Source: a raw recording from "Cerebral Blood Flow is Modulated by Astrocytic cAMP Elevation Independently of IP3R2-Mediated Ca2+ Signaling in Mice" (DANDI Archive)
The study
The authors express bPAC, a bacterial enzyme that makes cAMP under blue light, in mouse cortical astrocytes by AAV. They ask whether raising astrocyte cAMP changes blood vessel diameter, and whether that needs calcium release through the IP3 receptor type 2. Control mice, IP3R2 knockouts, startle and whisker stimulation serve as comparisons.

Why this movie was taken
It is one of several one-photon recordings of astrocyte cAMP around a blue-light pulse, in bPAC and control mice, awake or anaesthetised; it was not chosen for what it shows. This is an awake 11-week male bPAC mouse, somatosensory cortex seen from above. Left: fluorescence of Pink Flamindo in astrocytes (brighter when cAMP rises); vessels are dark, single cells not resolved. Right: smoothed change from the first 18 s (mid-grey none, white brighter, black dimmer; range ±12.5%). Blue light is on from 18.9 to 19.9 s; an even flash then is light leaking into the camera. The 150 frames, 0.8 s apart (each averages 4 raw frames), cover 0 to 119.2 s, an excerpt of a longer recording. Blood volume, movement and bleaching also alter brightness; motion and bleaching are uncorrected. Scale not recorded; the view may be rotated or mirrored.

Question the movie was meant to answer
Does the astrocyte cAMP signal change after the blue-light pulse, and if so when, where and for how long?

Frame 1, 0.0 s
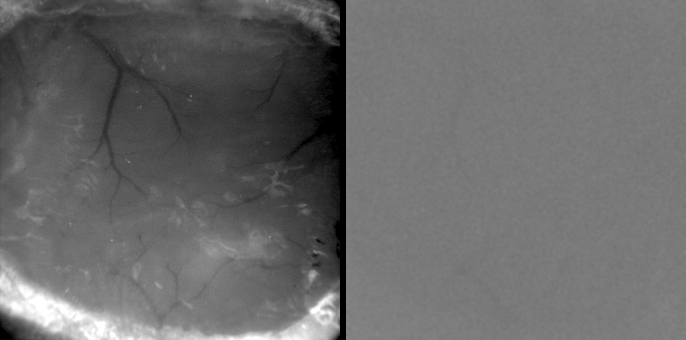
Cortical astrocytes are at their pre-stimulus resting state here. These cells tile the cortex, with fine processes around synapses and endfeet wrapped around blood vessels, so they sit between neuronal activity and blood supply. Their cAMP is normally made by adenylyl cyclases, driven for example by noradrenaline at β-adrenergic receptors, and broken down by phosphodiesterases. The experiment bypasses those receptors: blue light will switch on bPAC, which makes cAMP from ATP directly inside the astrocytes. In other work bPAC stays active for some seconds after light ends, so cAMP could keep building after the pulse, until breakdown overtakes synthesis.

Pink Flamindo pools the signal of many astrocytes into a diffuse glow, crossed by branching surface vessels that look dark because blood absorbs light and carries no sensor. The uneven glow probably mixes sensor expression, depth and overlying tissue, so it is not a map of cAMP level.

The change map is almost uniformly mid-grey, so astrocyte cAMP is close to its own pre-light average across the window; this does not give its absolute concentration. Faint traces along some vessels more likely reflect slight movement or blood volume than local cAMP. Because the mouse is awake, arousal could still shift cAMP or blood volume before the light.

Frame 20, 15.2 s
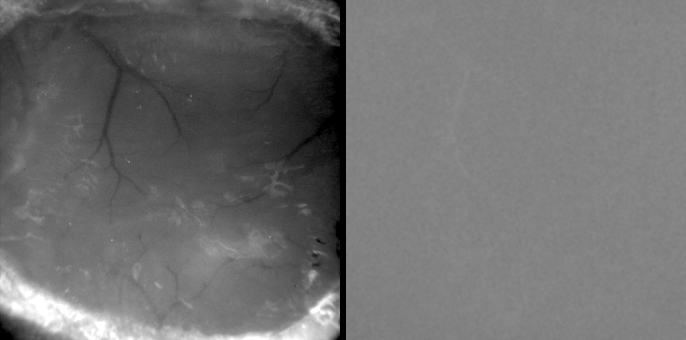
Astrocyte cAMP stays at its resting balance through this light-free interval, with synthesis and breakdown apparently matched. Pink Flamindo wanders less than one percent around its pre-light average, slightly low at 0 and 4.8 s and slightly high at 3.2, 6.4 and 15.2 s, with no sustained rise or local patch. So bPAC shows no sign of detectable activation by the imaging light. Steady dark activity, which in other work raises resting cAMP in some cells (PMC8522238), would be hidden in the baseline.

The large branching vessel is the one structure that stands out: its line is faintly dark when the whole field is dim and faintly bright at 15.2 s, when the field is slightly bright. The two tend to rise and fall together, which would fit small swings in blood volume, as in spontaneous vasomotion: less blood absorbs less light. A sideways shift of the brain is a poor explanation, because the tissue stays almost perfectly still. No diameter change is clear. Any response to blue light must exceed this background.

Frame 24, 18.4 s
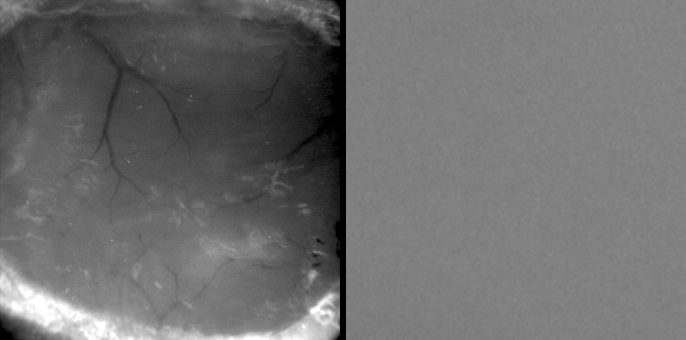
Astrocyte cAMP is still at its resting balance just before the blue light: Pink Flamindo is within half a percent of its pre-light average, with no rising patch and no light leak yet. It was marginally high at 15.2 and 16.0 s, marginally low at 16.8 and 17.6 s, and is back near the average now. A shift this small, even and quick to reverse is no evidence of a cAMP change; small swings in blood volume could produce it.

The large vessel swings with the field: its faint bright line peaks at 15.2 s, fades at 16.0 s while the field is still slightly bright, and turns faintly dark at 16.8 s as the field dims. This keeps blood volume as the simpler explanation, since the brain shows no measurable sideways shift. With no ramp under way, a later sustained rise could not be explained as the continuation of a trend already visible here.

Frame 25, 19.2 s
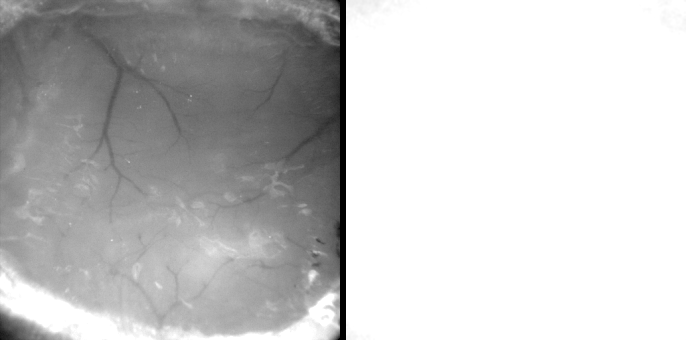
The blue pulse has now reached the cortex, so the astrocytes' bPAC should be switching on. In other work its flavin-binding light sensor responds to blue light within a second or so, and the attached cyclase then turns ATP into cAMP without needing any receptor or noradrenaline.

This step cannot be seen here. The whole field brightens at once, within one frame, and pushes the change map past its +12.5% limit almost everywhere, including the margin around the exposed cortex. cAMP made by enzymes would be expected to build up more gradually and to follow where astrocytes carry bPAC and Pink Flamindo, so this is light leaking into the camera, and any early cAMP rise is hidden beneath it.

The large vessels keep their course with no obvious change in width, although a small dilation would be hard to detect through the added light. The first usable reading of cAMP will come once the pulse has ended.

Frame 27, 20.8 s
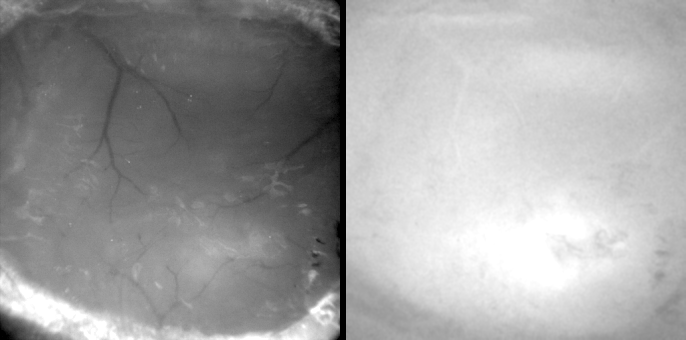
Astrocyte cAMP is probably now above rest, as expected if bPAC keeps making it faster than phosphodiesterases break it down. At 20.8 s, the first frame clear of the light pulse, Pink Flamindo is about 10% above baseline over most of the cortex and 13 to 14% in the patch that already glowed most. The drop since 20.0 s is not evidence of cAMP breakdown, because that frame still contains the end of the light leak.

In a control mouse given the same pulse, the sensor is already back within half a percent of baseline in the matching frame. Residual leak, or a direct effect of blue light on the sensor, is therefore unlikely; blue light alone also did little to Pink Flamindo in cultured cells (PMC5544736). The uneven rise may reflect more bPAC, or more blue light reaching that patch. Irregular tissue within it changes less, perhaps because its own glow dilutes the sensor signal. The margin rises by about 3 to 6%, which the control margin does not, so this is probably sensor light scattered from the cortex.

The large vessel is briefly brighter against its surroundings, which fits slightly less absorbing blood; its width is unchanged.

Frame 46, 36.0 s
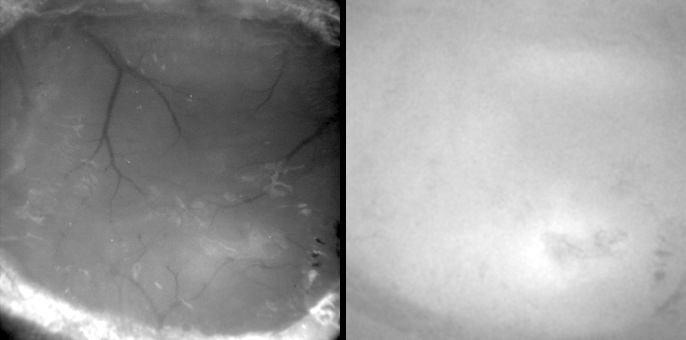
Astrocyte cAMP probably stays near its peak for at least 16 s after the pulse, with synthesis and breakdown roughly matched. Pink Flamindo climbs slightly at 21.6 s, drops by about 2 percentage points by 24 s, regains part of this by 32.8 s, and is still about 8.5% above baseline at 36.0 s. It dips and recovers in place, with no travelling front, which fits local bPAC activation.

The early dip is better read as blood than as cAMP breakdown. From 22.4 to 24.8 s the large vessel, its branches and vessels at the window edge darken together, the trunk standing out about 12% more than before the light, and most of this is gone by 27 s. The whole field dims with them, even the margin. A brief rise in absorbing blood would do both, though the trunk is not measurably wider. Vessels also darken early in other awake bPAC mice, and more weakly and briefly in a control. The animal seeing the light could contribute: stimulation light dims even an inert fluorescent protein in other work (PMC12119086). The fainter darkness that remains is no sign of sustained dilation, because a brighter sensor around a vessel raises its contrast anyway.

This plateau is long for bPAC, whose activity decays in the dark with a time constant near 10 s (PMC8522238). Clearance may be slow, or the sensor near its ceiling.

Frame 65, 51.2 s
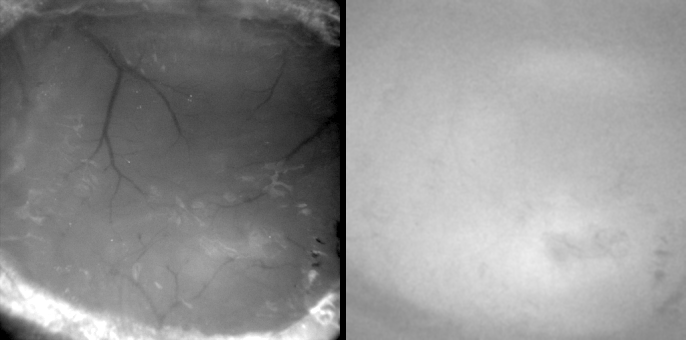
Astrocyte cAMP is probably drifting back toward rest, with phosphodiesterases clearing it faster than bPAC's waning activity replaces it. Pink Flamindo fades gradually from about 8.5 to 7% above baseline between 36.0 and 51.2 s, yet about 31 s after the pulse it is still clearly raised everywhere. The strongest patch weakens in place and the regional pattern is kept, which again fits local synthesis and breakdown rather than spread between cells.

Bleaching is unlikely to explain the decline: there was no downward trend before the light, and a control mouse shows none over the same period. The cortical margin fades in parallel, as expected if it carries scattered sensor light.

The large vessel darkens and recovers three times, near 40.8, 43.2 and 48.0 s, and the whole field dims slightly each time. The trunk is not measurably wider. This waxing and waning resembles spontaneous vasomotion more than a lasting dilation, and it puts half-percent wobbles on the sensor trace that need not be cAMP.

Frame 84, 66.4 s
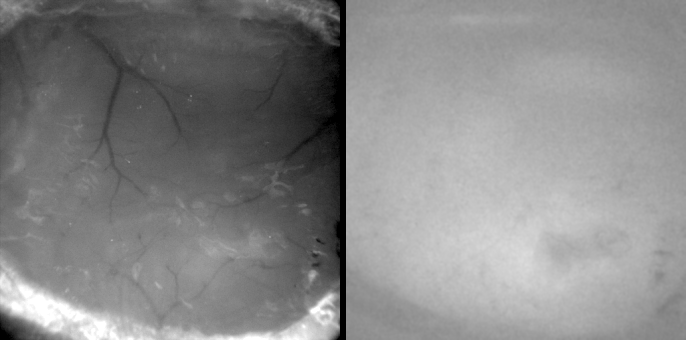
Astrocyte cAMP probably keeps falling toward rest without reaching it, with phosphodiesterases still working through the excess as bPAC synthesis wanes. Pink Flamindo falls from about 7 to 5% above baseline between 51.2 and 66.4 s, and more than 46 s after the pulse it remains raised over the whole cortex, highest where it was strongest before. The margin stays lower than the cortex throughout, as expected for scattered light from sensor-bearing astrocytes.

A vascular event interrupts the decline. From 55.2 to 60 s the large vessel's trunk and branches brighten, peaking at 56.8 s, and the whole field rises by about 1 percentage point before falling back. The trunk loses about an eighth of its contrast and looks 2% narrower, so a brief constriction or loss of blood volume is plausible. A focus change would have blurred and widened it, and the sideways shift is too small to draw the line. The window edge brightens at the same time, so the mouse may have moved or become aroused; in other work the start of locomotion raises even an inert fluorescent protein by about 1% (PMC12119086). The field's brief rise is therefore not evidence of new cAMP.

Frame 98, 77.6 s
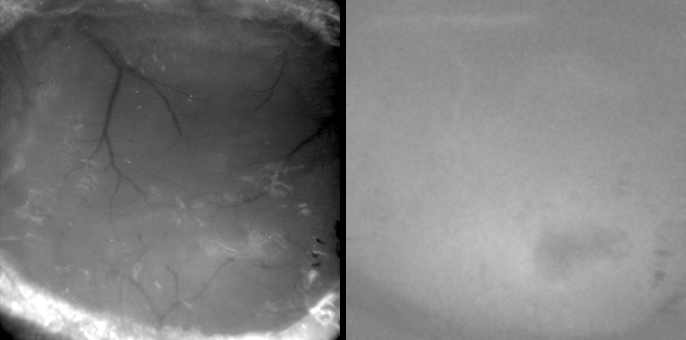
Astrocyte cAMP is probably falling faster now, with phosphodiesterases removing more than any remaining synthesis adds. Pink Flamindo loses about 0.16 percentage points per second from 60 to 77.6 s, against about 0.09 between 28 and 56 s, and passes half its plateau near 72 s, about 52 s after the pulse. First-order clearance of a cAMP load would instead slow down as it went. The strongly and weakly responding areas lose similar amounts, so the excess is now clearest around the patch that started highest. That could mean phosphodiesterases working near their top rate, or a sensor that was near its ceiling earlier; the movie cannot tell these apart. The irregular tissue in the patch stays lower than its surroundings.

The decline is not perfectly smooth: the field rises slightly at 68.8 to 69.6 s and again at 76.0 s. The large vessel brightens faintly in both, as smaller amounts of absorbing blood would allow, so these swings need not be cAMP synthesis. The window edge is bright with the first and normal during the second, so movement of the animal cannot explain both. No clear vessel diameter change is seen.

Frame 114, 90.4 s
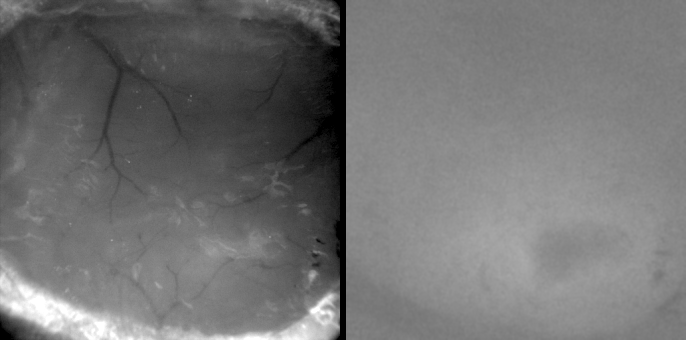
Astrocyte cAMP has probably returned close to rest in the more weakly responding cortex, while a small excess persists where the response was strongest. About 70 s after the pulse, Pink Flamindo is within about 1% of baseline around the large vessel's trunk but still about 3% above it in the patch that responded most. The patch fades in place, which again fits a larger local load being cleared by phosphodiesterases, with little bPAC synthesis probably left.

The decline carries small field-wide rebounds at 78.4, 84.8 and 87.2 s. The large vessel brightens faintly at each of them and loses its line between, by 80.0 and 86.4 s. Less absorbing blood would brighten both, so these wobbles need not mean changing enzyme rates. Bleaching is a small concern, because a control mouse shows no steady loss, but the baseline itself is only good to about 1%, which matters now that the signal is small.

The vessel's reversals argue against a sustained diameter change following the sensor signal.

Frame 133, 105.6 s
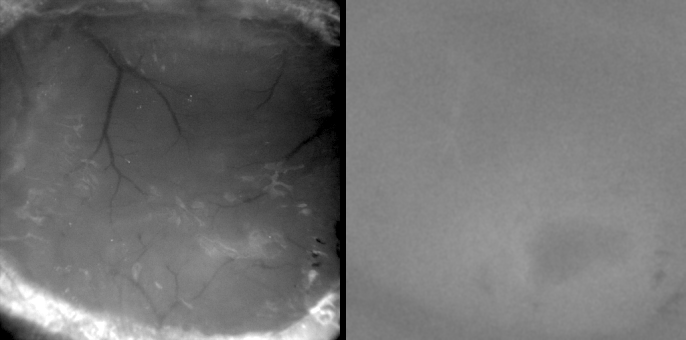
Astrocyte cAMP probably keeps relaxing toward rest, now almost there over most of the cortex. About 86 s after the pulse, Pink Flamindo is within about half a percent of its pre-light average around the large vessel and about 1.5 to 2% above it beside the irregular tissue, where the response was strongest. That excess was about 3% at 90.4 s and shrinks in place, as expected when phosphodiesterases clear the last of a local load.

The large vessel brightens at 93.6 and most clearly at 101.6 s, and loses the line at 95.2 and 103.2 s. The whole field brightens and dims with it, by over 1 percentage point at 101.6 s, so swings in absorbing blood now outweigh the loss of cAMP signal from one moment to the next. The two peaks are 8 s apart, within the 0.05 to 0.25 Hz range of bursting cerebral vasomotion in awake mice (PMC12361817), although two peaks do not establish a rhythm. Brain movement is a poor explanation, since the tissue holds its position and the window edge stays quiet. The reversals argue against a sustained diameter change following cAMP.

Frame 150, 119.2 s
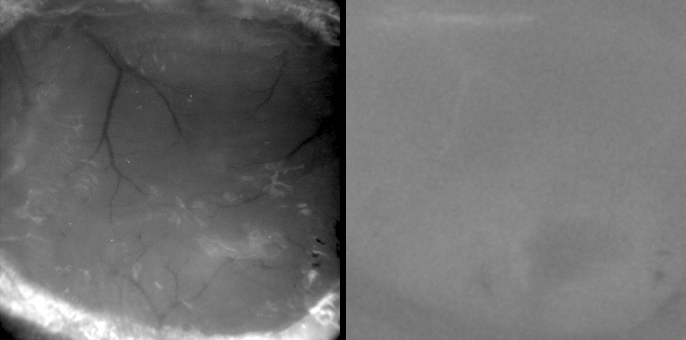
Astrocyte cAMP has probably returned close to rest over the cortex, about 99 s after the pulse. Pink Flamindo ends near its pre-light average, with at most half a percent of excess around the patch that responded most. A control mouse wanders by about 1% over the same time and other awake bPAC mice end about 2% below baseline, so neither a small cAMP remainder nor a small undershoot can be excluded. The overall course, high once the light clears, then a plateau and a decline in place, fits local bPAC synthesis outlasted by phosphodiesterase clearance.

A vascular event interrupts the end of this decline. From 108.8 s the large vessel and its branches, another vessel at the window's edge and small vessels near the patch brighten together, stay bright from 109.6 to 116.8 s, and fade by 117.6 to 119.2 s. The whole field rises by about 1 percentage point. The trunk loses about a sixth of its pre-light contrast and looks about 2% narrower than just before, which favours a brief constriction or blood-volume drop; a sideways shift or loss of focus does not fit. The window-edge streak appears with it and outlasts it, so the animal probably moved or became aroused. Such late field brightening is not evidence of new cAMP.

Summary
Astrocytes balance cAMP synthesis against breakdown by phosphodiesterases. Here blue light adds synthesis through bPAC, bypassing the noradrenaline receptors. Before the light (0 to 18.4 s), Pink Flamindo stayed within one percent of its average. During the pulse (19.2 s), light leak hid any cAMP change. In the first clear frame, 20.8 s, the sensor was about 10% above baseline over most of the cortex and 13 to 14% in the strongest patch. After a brief dip at 24 s, with vessels darkened by extra absorbing blood, it held a plateau near 9% to about 33 s. It then fell in place without a travelling front, faster after 56 s, passing half its plateau near 72 s and nearing baseline by 105.6 to 119.2 s. The simplest reading is that bPAC raised cAMP locally and quickly, then phosphodiesterases cleared it as bPAC switched off, though the movie measures neither enzyme. Vessels brightened and darkened repeatedly, most at 22.4 to 24.8, 56.8, 101.6 and 109.6 to 116.8 s, and the field moved with them. These are probably blood-volume changes. No sustained widening of the large vessel was detected.

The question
Yes, the astrocyte signal rises after the pulse: Pink Flamindo is steady through 18.4 s and raised from 20.8 s. Onset within the flash cannot be timed. The rise covers the cortex and is strongest in the patch that already glowed most. It halves about 52 s after the pulse and is near baseline 86 to 99 s after it. A control mouse given the same pulse shows no rise once the leak ends and no steady fade, so light effects on the sensor and bleaching are poor explanations. Other awake bPAC mice show the same rise and slow fall. This supports bPAC-made cAMP, with two limits: only one control was compared, and blood volume adds swings of 1 to 2 percentage points.

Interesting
1. The irregular tissue within the strongest patch fades ahead of its surroundings: the gap is about 1.5 to 2 percentage points at 36.0 s, 2.5 at 66.4 s and 1 at 119.2 s. Two other recordings of this mouse show the same, so it is probably a lasting local property, such as weaker bPAC, faster clearance or overlying tissue, rather than a chance event. The difference is clear, the cause uncertain. A cAMP-insensitive red protein and haemoglobin imaging would separate them.

2. The signal holds, then falls faster, and halves about 52 s after the pulse, although bPAC activity decays in the dark with a time constant near 10 s (PMC8522238). Phosphodiesterases may work near their top rate, or the sensor may sit near its ceiling early on. Moderately sure of the time course, unsure why. Graded pulses and a phosphodiesterase inhibitor would test this.

3. The large vessel and the whole field brighten and dim together, at irregular intervals of about 7 to 15 s, before a longer brightening at 109.6 to 116.8 s. The tissue barely shifts and the trunk narrows slightly rather than blurring, so blood volume is the likely link. Vasomotion and arousal-linked constriction are both possible, with low confidence in which. The early darkening at 22.4 to 24.8 s may be a response to bPAC or to the animal seeing light. Haemoglobin imaging with pupil and movement tracking, in more controls, would test these.

